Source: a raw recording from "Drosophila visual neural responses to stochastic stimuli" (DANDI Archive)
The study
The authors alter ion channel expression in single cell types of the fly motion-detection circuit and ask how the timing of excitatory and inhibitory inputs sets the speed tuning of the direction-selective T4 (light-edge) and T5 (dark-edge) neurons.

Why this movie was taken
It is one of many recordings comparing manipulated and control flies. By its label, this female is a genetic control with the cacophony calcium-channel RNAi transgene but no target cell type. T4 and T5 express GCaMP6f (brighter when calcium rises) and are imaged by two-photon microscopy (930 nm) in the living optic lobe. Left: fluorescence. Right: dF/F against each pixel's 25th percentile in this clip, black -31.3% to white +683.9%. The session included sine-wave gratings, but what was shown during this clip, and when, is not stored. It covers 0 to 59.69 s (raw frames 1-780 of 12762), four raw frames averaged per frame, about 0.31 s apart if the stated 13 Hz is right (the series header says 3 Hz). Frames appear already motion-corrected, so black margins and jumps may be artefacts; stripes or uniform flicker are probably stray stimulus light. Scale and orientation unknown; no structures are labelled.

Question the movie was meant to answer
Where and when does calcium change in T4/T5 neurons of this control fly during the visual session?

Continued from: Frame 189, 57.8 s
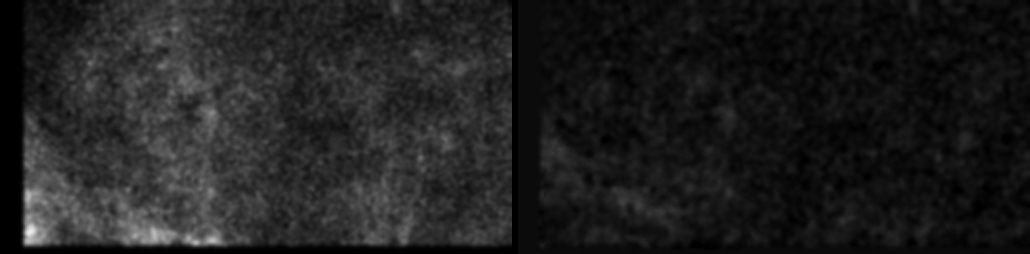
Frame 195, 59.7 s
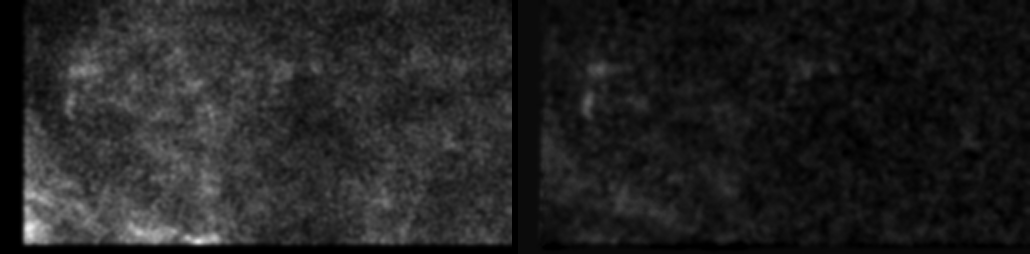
A small set of T4/T5 neurites in the upper neuropil, at its margin on the border band's side, begins to take up calcium as the clip ends. The neuropil is at rest through 59.1 s apart from the streak beside the band. A faint signal appears at 59.4 s, and by 59.7 s it has resolved into a short patch and a separate upright strand below it, both raised in dF/F. A weaker pair of spots rises farther across the upper neuropil. The band stays in place and most of the neuropil does not brighten, so local calcium entry is likelier than refocusing.

These neurites partly overlap the branched group that opened the second outward pass at 23.1 s. They could therefore be the onset of another visual response, which is supported by other control flies of this dataset also becoming active from about 58 s. Spontaneous activity remains possible, and the clip stops before neighbours could show which.

A third reverse wave at the earlier 12.3 s spacing would have begun near 57.2 s and still been running at 58 s, but none is seen, so that spacing does not continue either. The streak beside the band persists to 59.4 s and weakens only slightly, still consistent with slow drift or refocusing.

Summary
T4 and T5 neurons compare excitatory and inhibitory inputs that arrive from neighbouring points in space with different delays, so motion in one direction drives them best. The lobe preserves a map of visual space, so a moving feature should recruit neighbouring columns in turn.

GCaMP6f shows neurites at resting calcium for most of the minute, broken by four travelling signals. Two move away from the border band (11.4 to 13.5 s and 23.1 to 25.5 s). Two move toward it from the far edge (32.6 to about 34.8 s and 44.9 to about 47.4 s), and these are the stronger. Each site is active for less than a second, then falls back as its neighbours rise, and rest returns after each pass. Small groups also brighten alone, near 0, 8, 37.8, 49.2 and 59.7 s. Four other control flies of this dataset show waves in the same directions at nearly the same times, so the waves are very probably driven by a shared visual stimulus, although its identity is not recorded.

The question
The movie answers this partly. It shows when and where calcium rises. The outward passes run along the lower neuropil, the second after opening with a bright branched group in the upper neuropil on the band's side (23.1 s). The reverse passes run along an oblique strip (33.5 and 45.8 s), where the signals are clearest. The upper neuropil takes part in the passes with weaker groups moving the same way (12.3 and 46.8 to 47.4 s), and also responds locally (8.3 and 59.7 s). Drift is an unlikely cause of the waves, because the border band stays nearly in place while the active zone crosses most of the neuropil. The slow signal beside the band (28 to 36 s and after 50 s) rises when the band's texture changes, so it is mostly refocusing, and the signal at the image margin is an artefact. The movie cannot tie any response to a known stimulus, separate T4 from T5, identify layers, or show an RNAi effect, since this fly is a control.

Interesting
1. The passes come in same-direction pairs, each 12.3 s apart, and the direction switches between pairs. The two members differ: the streak beside the band peaks briefly in the first of each pair (11.7 and 34.5 s) and not clearly in the second, and in the other control flies the first pass is the stronger. One explanation is a light edge and a dark edge moving the same way, driving T4 and then T5 or the reverse; another laboratory opens T4/T5 recordings with light and dark edges in four directions (PMC13211874). I am confident of the timing, moderately confident that the members differ, and unsure which edge came first. Aligning the full recording to stimulus logs would test it.

2. Some neurites seem to respond in both directions. The branched upper group that opens the second outward pass (23.1 s) partly overlaps the one that ends the second reverse pass (47.4 s), and neurites above the end of the band join passes both ways. Different subtypes may mingle there, or adjacent layers may be unresolved. My confidence is low to moderate. Imaging single subtypes, with anatomical landmarks and edges in four directions, would separate these.

3. A second, weaker track runs through the upper neuropil beside the main strip. Its groups step outward in the first pass (12.0 to 12.6 s) and toward the band in the last (45.8 to 47.4 s), across a dimmer gap. It may be a second layer or compartment mapping the same columns. My confidence is moderate that the track exists and low on what it is. Repeated trials with T4-only and T5-only drivers and volumetric imaging would show whether the two tracks always respond together.

